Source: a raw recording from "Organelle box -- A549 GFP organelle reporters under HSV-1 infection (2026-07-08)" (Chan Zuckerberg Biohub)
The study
Live A549 human lung adenocarcinoma cells, each well carrying one GFP-tagged organelle marker, were left uninfected or infected with mCherry-tagged herpes simplex virus 1 at MOI 3 and imaged by spinning-disk confocal every 3 h. With this marker there are 18 uninfected and 32 infected fields.

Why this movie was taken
It is one control field of a collection that pairs organelle, label-free, nuclear and virus signals; it was not chosen for what it shows. Top left: GFP-TOMM20, mitochondrial outer membrane, maximum projection that may not span the whole cell depth. Top right: phase reconstructed from brightfield, one plane. Bottom left: the virus's mCherry channel, one plane; no virus was added to this well. Bottom right: Hoechst (DNA), one plane. Seven frames, at 0 to 18 h after virus was added to the infected wells; 0.351 µm per pixel. Fluorescence is shown with gamma 0.7 at fixed contrast, and the brightest parts can saturate. Bleaching, drift and focus are uncorrected. Cells can move, divide or detach unseen between frames.

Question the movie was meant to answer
Without virus, how do the mitochondria, nuclei, cell shape and cell number look over 18 h, and does anything change?

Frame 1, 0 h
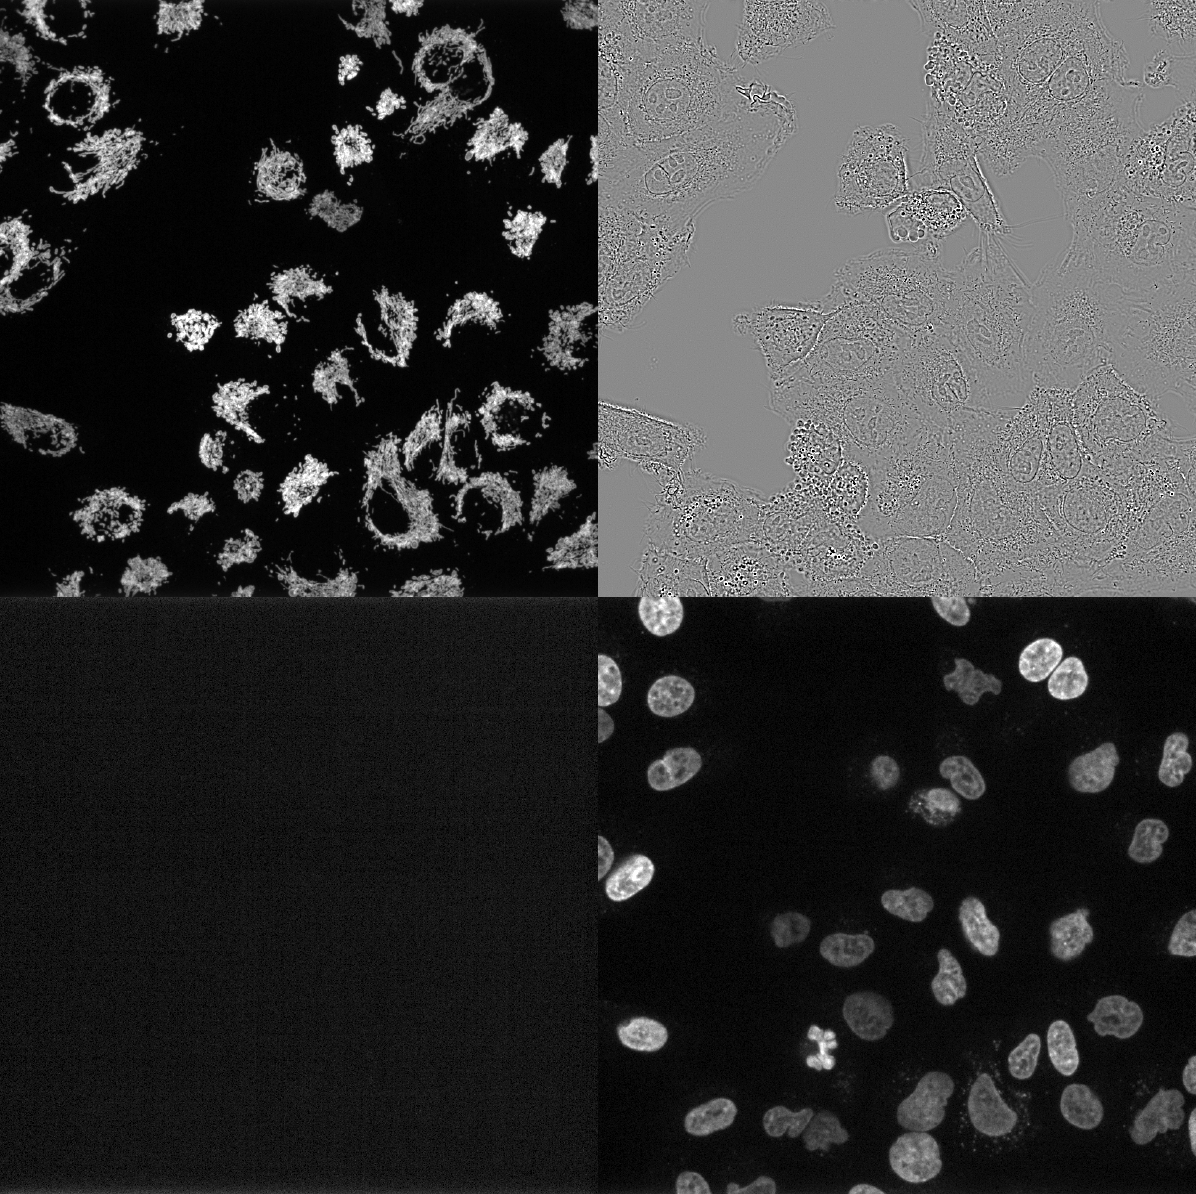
These are A549 cells, an epithelial line from human lung adenocarcinoma, growing as a flat sheet with open substrate still to spread into. TOMM20 belongs to the import complex of the mitochondrial outer membrane, so its GFP tag outlines the organelles. Mitochondria normally travel along microtubules and keep fusing and dividing, and their shape reflects that balance as well as metabolism and stress. No virus was added here, so this well shows what growth, crowding and repeated imaging do by themselves, the baseline for judging HSV-1 effects.

At 0 h most cells look attached and well spread, with mitochondria clustered around or capping the nucleus. The networks already differ between neighbours: some cells hold long filaments that wrap the nucleus, while others have short rods or swollen-looking rings and grains, so fragmentation alone will not signify infection. Most nuclei are in interphase, oval to deeply lobed with textured chromatin, as expected in an aneuploid tumour line. One cell has compact, bright, branched chromatin within a rounded, granular group; it could be an abnormal mitosis or a dying cell, and one frame cannot decide. A few other cells are also rounded and granular, probably stressed. The mCherry channel shows no cell-shaped signal, consistent with no infection.

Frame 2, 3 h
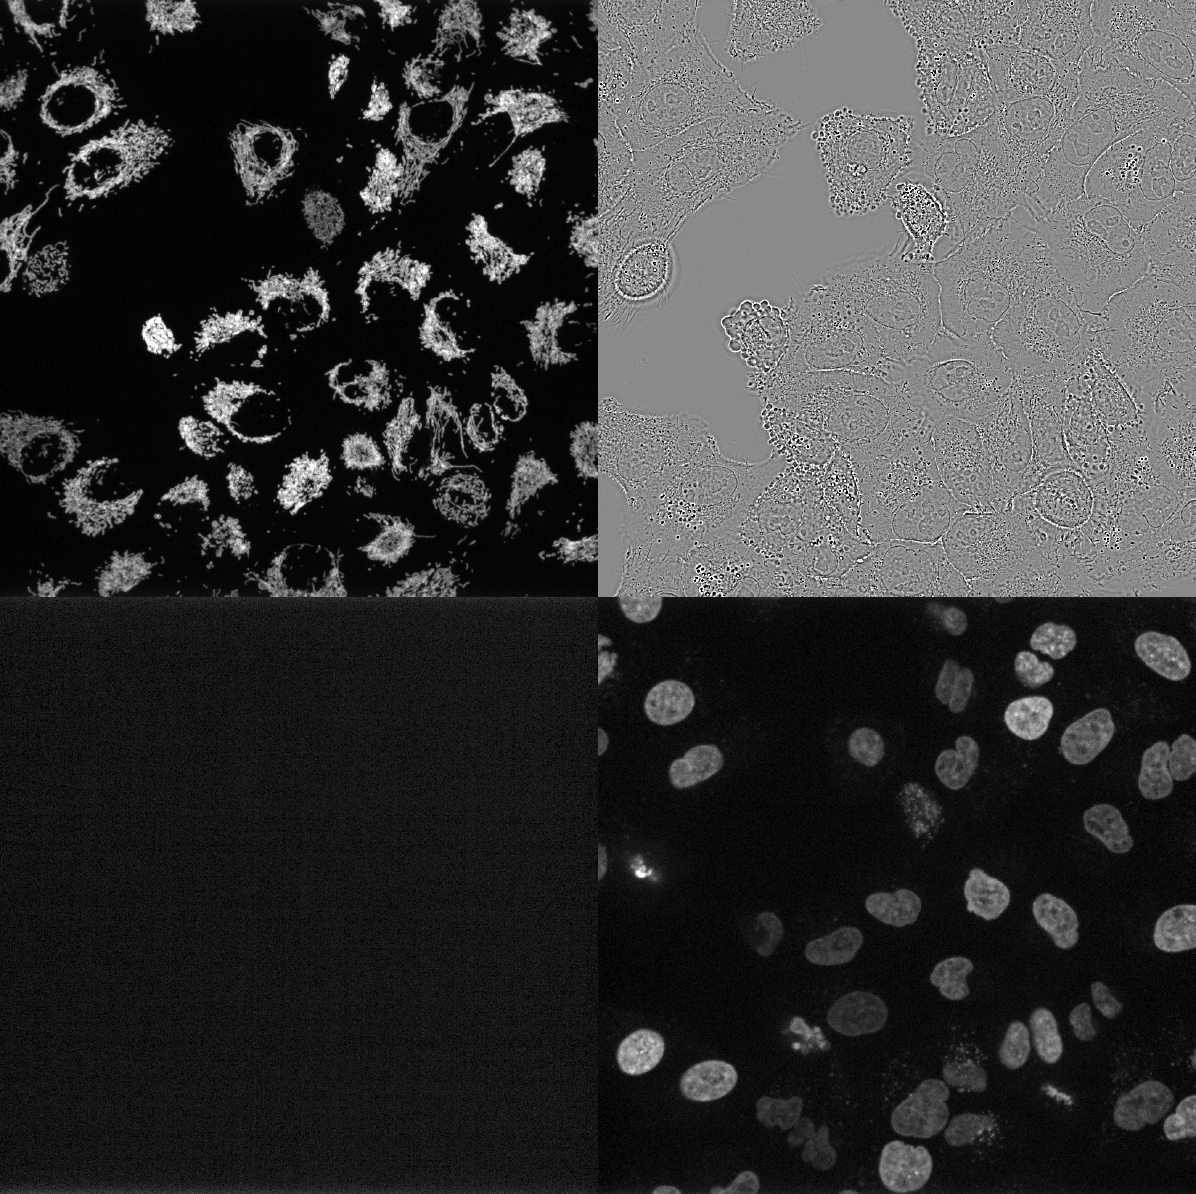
The sheet is proliferating, and a few cells look sick or abnormal, both without virus. Near the lower edge, a cell that was in interphase has entered mitosis: it has rounded up, its chromosomes lie in a metaphase-like bar, and TOMM20-labelled mitochondria are scattered around them, many still as curved threads, which helps both daughters inherit some. Two other single nuclei nearby have each been replaced by a pair of smaller ones with separate mitochondrial clusters, and so has one of the two touching bright nuclei in the upper sheet, so at least three more cells probably divided between frames. A rounded cell at the left margin, with bright compact DNA, is probably mitotic but could be dying.

At the edge of the open space, the cell with swollen, ring-like mitochondria has contracted and is blebbing over a dim nucleus, suggesting injury or early death. The cell with branched chromatin still has irregular clumps after 3 h, longer than mitosis usually lasts, which favours an abnormal mitosis or death. In contrast, the granular isolated cell has spread, and its mitochondria now form long filaments. Some rounded cells therefore recover. mCherry remains empty.

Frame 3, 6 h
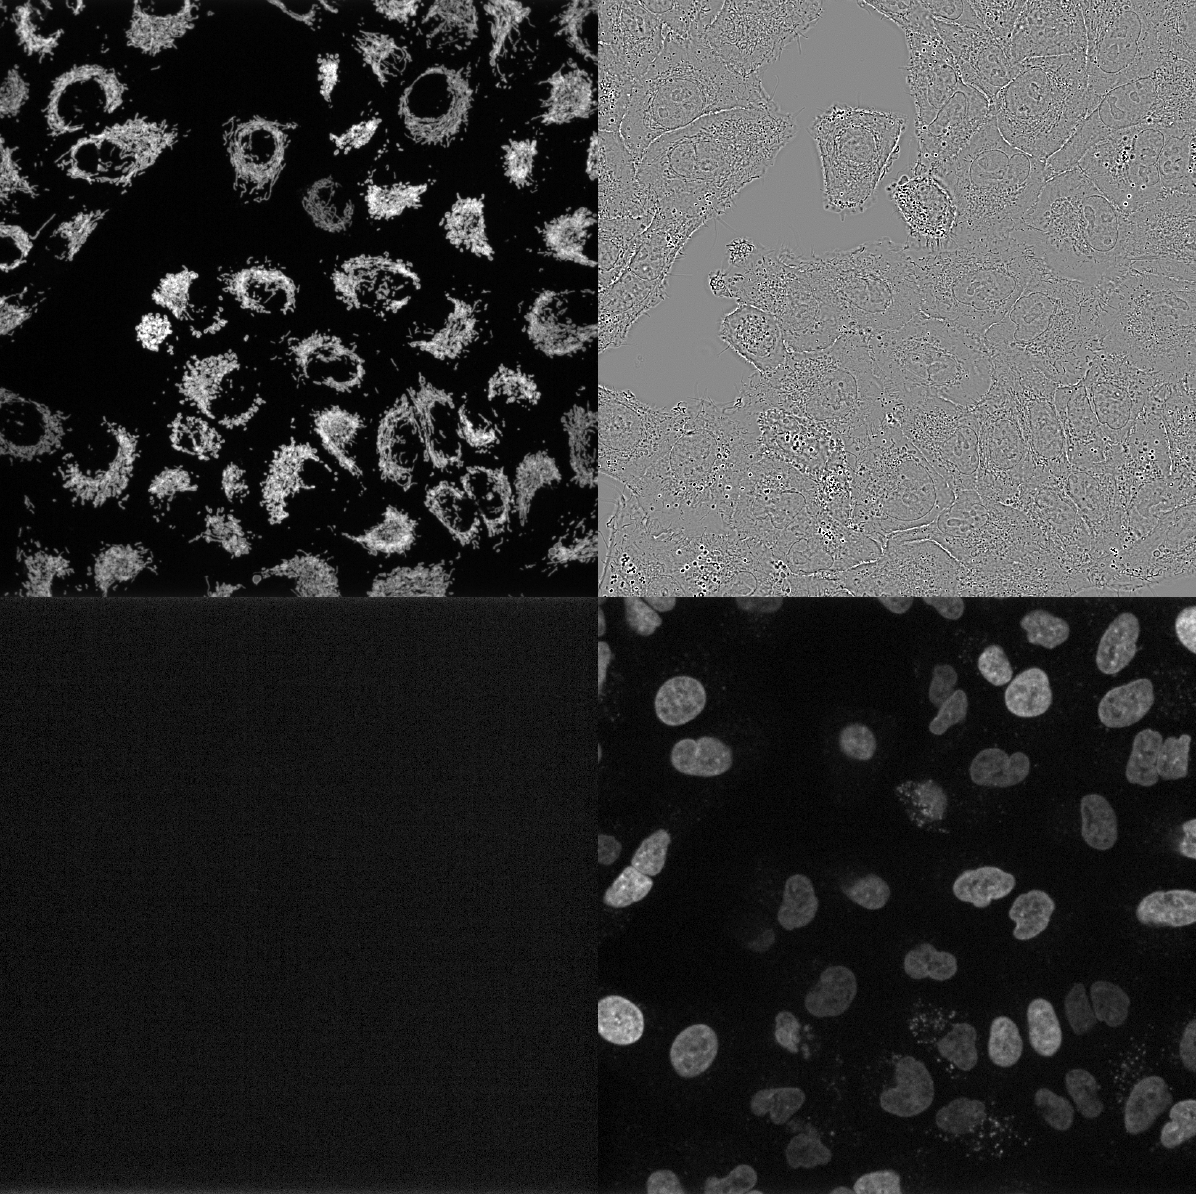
The sheet keeps growing and spreading, and two cells that had rounded up have finished dividing. Where the metaphase cell stood there are now two small interphase nuclei, each with its own TOMM20-labelled network, so the scattered mitochondria were shared between the daughters. The rounded cell at the left margin has flattened into two touching nuclei, which makes mitosis, not death, the likely reading.

The blebbing cell did not go on to death, as I had suggested: it has lost most blebs and re-spread, though its mitochondria remain swollen rings and its nucleus dim. Its neighbour has moved toward the gap and now carries blebs at its edge. The branched chromatin has become a small nucleus with fragments beside it, fitting a faulty mitotic exit but not excluding death.

The margins have advanced into open substrate, probably by lamellipodial crawling. Rod-filled and filamentous cells still coexist, and mCherry stays empty.

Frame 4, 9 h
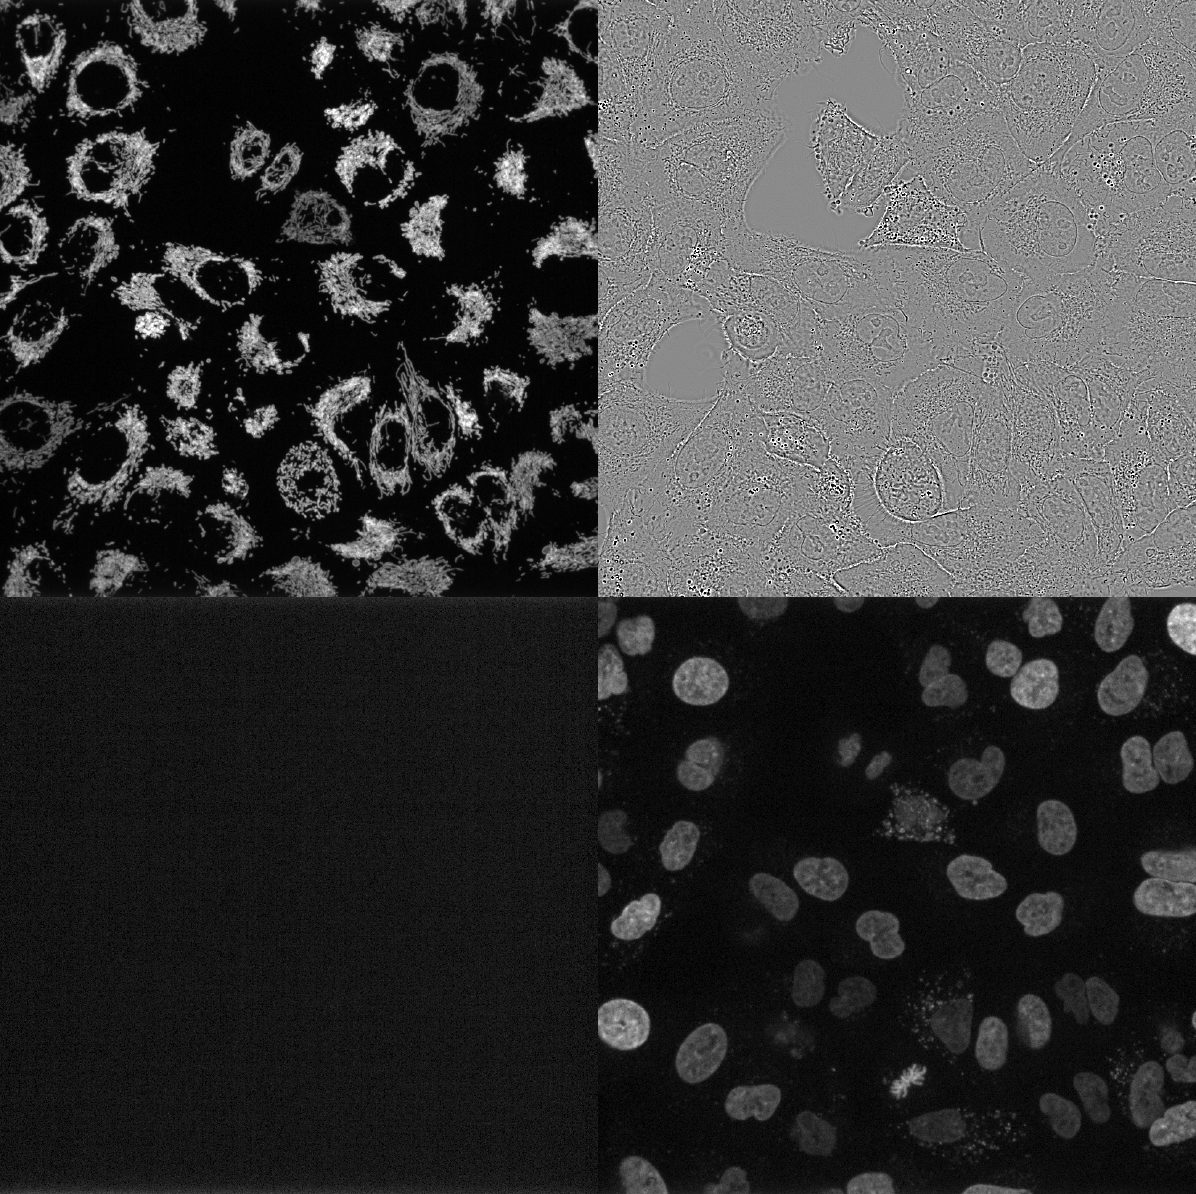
The sheet is closing its gap while cells keep dividing. Cells from facing margins have met, leaving two smaller openings, and bare substrate is now about 5% of the field; the neighbour that carried blebs has spread into this bridge, so its blebbing was reversible. The isolated cell in the gap has become two small nuclei, each ringed by its own TOMM20-labelled network, so it almost certainly divided between frames. So, probably, did a large cell above the faulty-mitosis cell: its single nucleus, about 240 µm² in the plane, has given way to two of about 160 µm² with separate mitochondrial clusters.

Lower in the sheet, a cell whose mitochondria formed a one-sided cap has rounded into mitosis. Its chromosomes form a ragged, metaphase-like plate and its mitochondria are short, separate pieces spread around it. In other cells, CDK1-driven Drp1 activity promotes such fission (PMC8595210); that is probably happening here.

The granular cell with spiky edges has flattened and shows a filamentous network. By contrast, the cell with swollen mitochondria is compact again and its nucleus barely visible, so its re-spreading did not last. The faulty-mitosis cell now has only faint, speckled DNA, perhaps degenerating or out of plane. mCherry stays empty.

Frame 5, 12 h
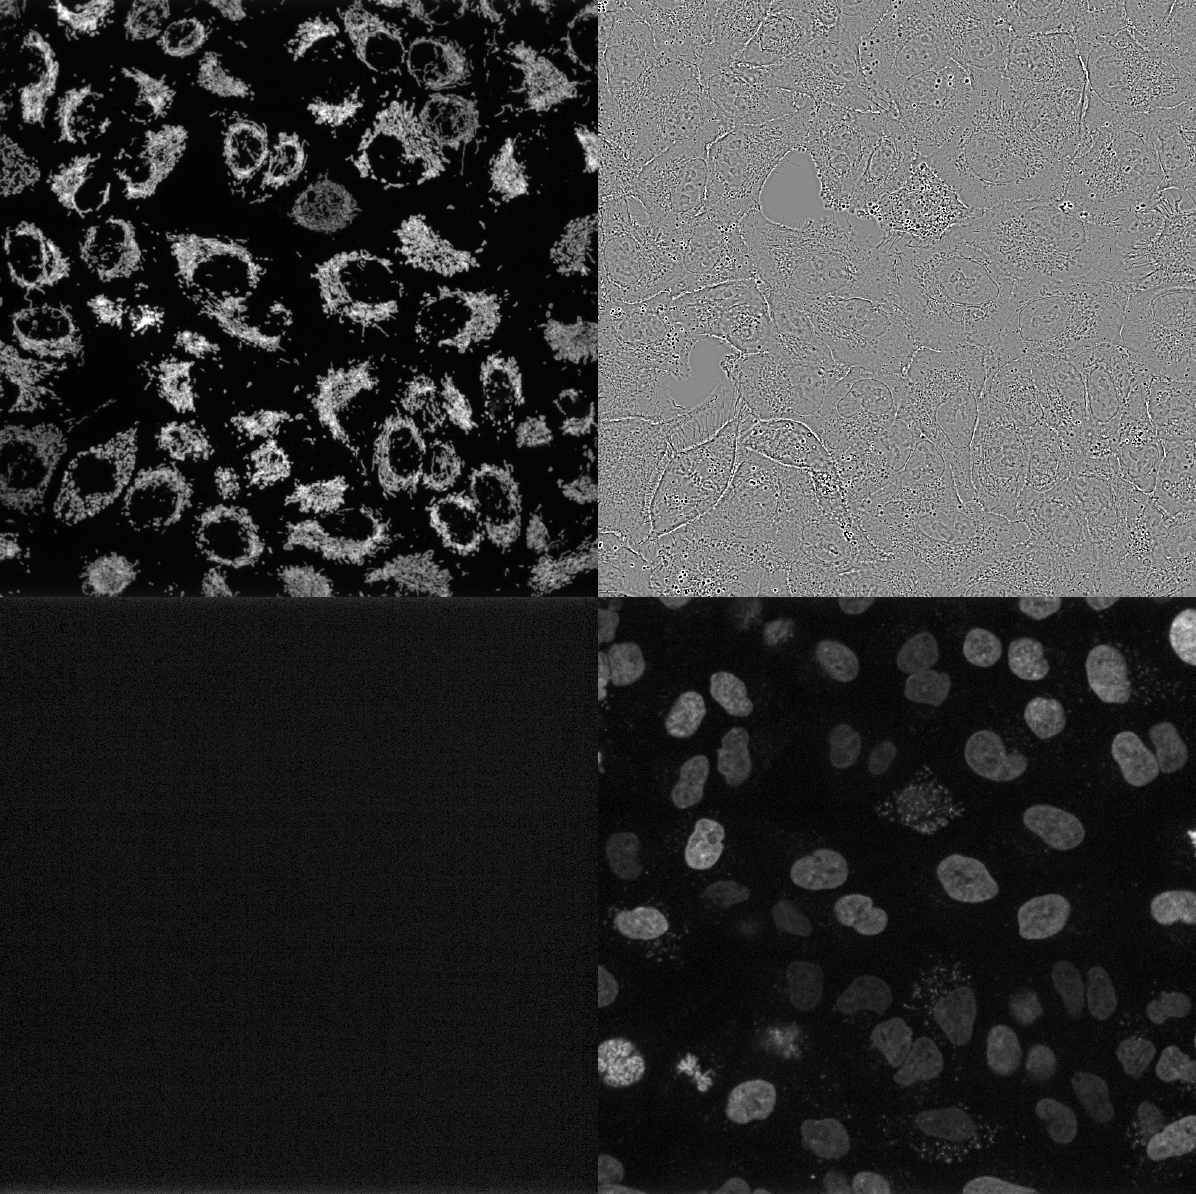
Division and spreading are together turning the open sheet into a nearly continuous layer, and this interval adds more nuclei than any earlier one. The cell that was in a metaphase-like state has given way to two adjacent interphase nuclei with separate TOMM20 networks. The cell that held the longest filaments also seems to have divided, as two small nuclei with shorter mitochondria lie in its place, as do pairs where larger nuclei stood near the upper left and in the upper sheet.

Lower left, a large cell with a one-sided mitochondrial cap has entered mitosis. Its chromosomes are condensed and irregularly aligned and its mitochondria are now short grains throughout the cell, a second example of probable mitotic fission. It remains angular, so it has not fully rounded. Its neighbour at the left edge has coarse, spotty chromatin, as in prophase, yet its mitochondria still surround the nucleus, and at the right edge a partly visible, contracted cell trailing retraction fibres over bright DNA is probably also mitotic.

The gap has shrunk to two small openings, about 1% of the field, and the daughters beside it have spread while their nuclei have roughly doubled in area. The swollen-mitochondria cell stays compact. The faulty-mitosis cell's DNA is brighter and ragged again, so its 9 h dimming was probably partly focal plane, not steady degradation. mCherry stays empty.

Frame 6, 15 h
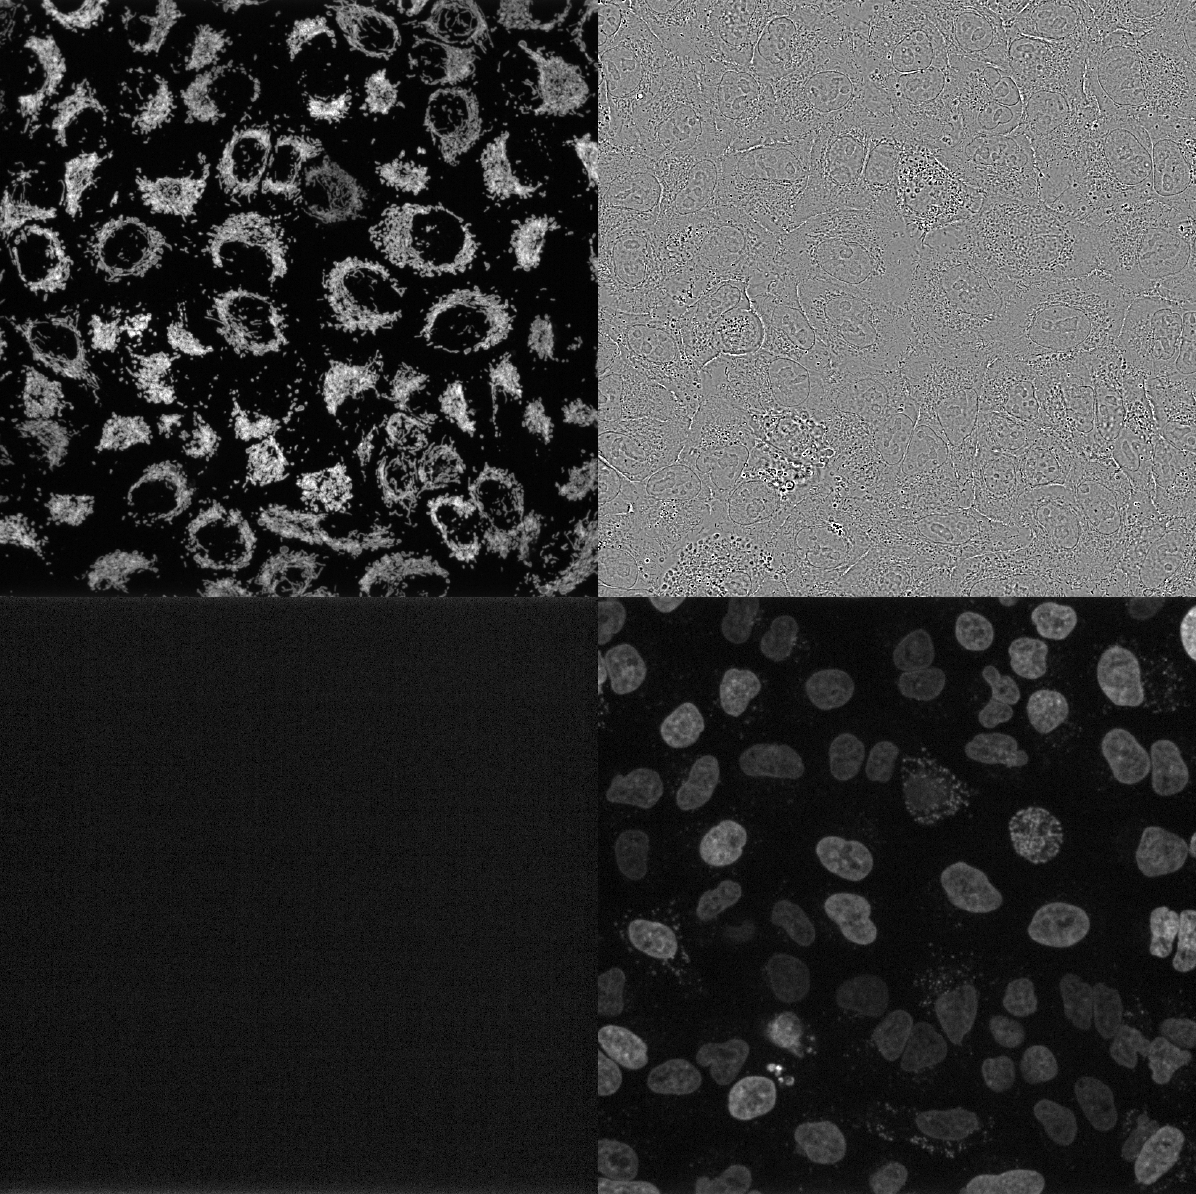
The cells have closed the last openings, and the layer now looks continuous in phase, yet proliferation has not visibly slowed. The angular mitotic cell has probably divided into two nearby nuclei with separate TOMM20 clusters, so its granular mitochondria fit a temporary mitotic state; the prophase-like nucleus at the left edge has also given way to a pair. At least two other large nuclei have been replaced by smaller ones with smaller mitochondrial clusters. One comes from the lobed cell in the upper sheet, where one apparent daughter nucleus is strongly lobed, so irregular nuclei arise here without virus.

A cell right of centre has spotty, condensed chromatin, as in prophase. Its mitochondria still form a perinuclear ring, so their dispersal probably comes later in mitosis.

The faulty-mitosis cell has a brighter, irregular nucleus and a coarse, blebbed surface, and compact, round DNA fragments lie about 14 µm away in coarse material between it and its neighbour's nucleus. This favours apoptosis after failed mitosis, though its TOMM20 signal remains and the fragments may be shed or already inside the neighbour. A small granular body beside this cell, with its own mitochondrial cluster but no nucleus in the plane at any earlier time, can no longer be found and may be part of that debris. The swollen-mitochondria cell stays compact, and mCherry stays empty.

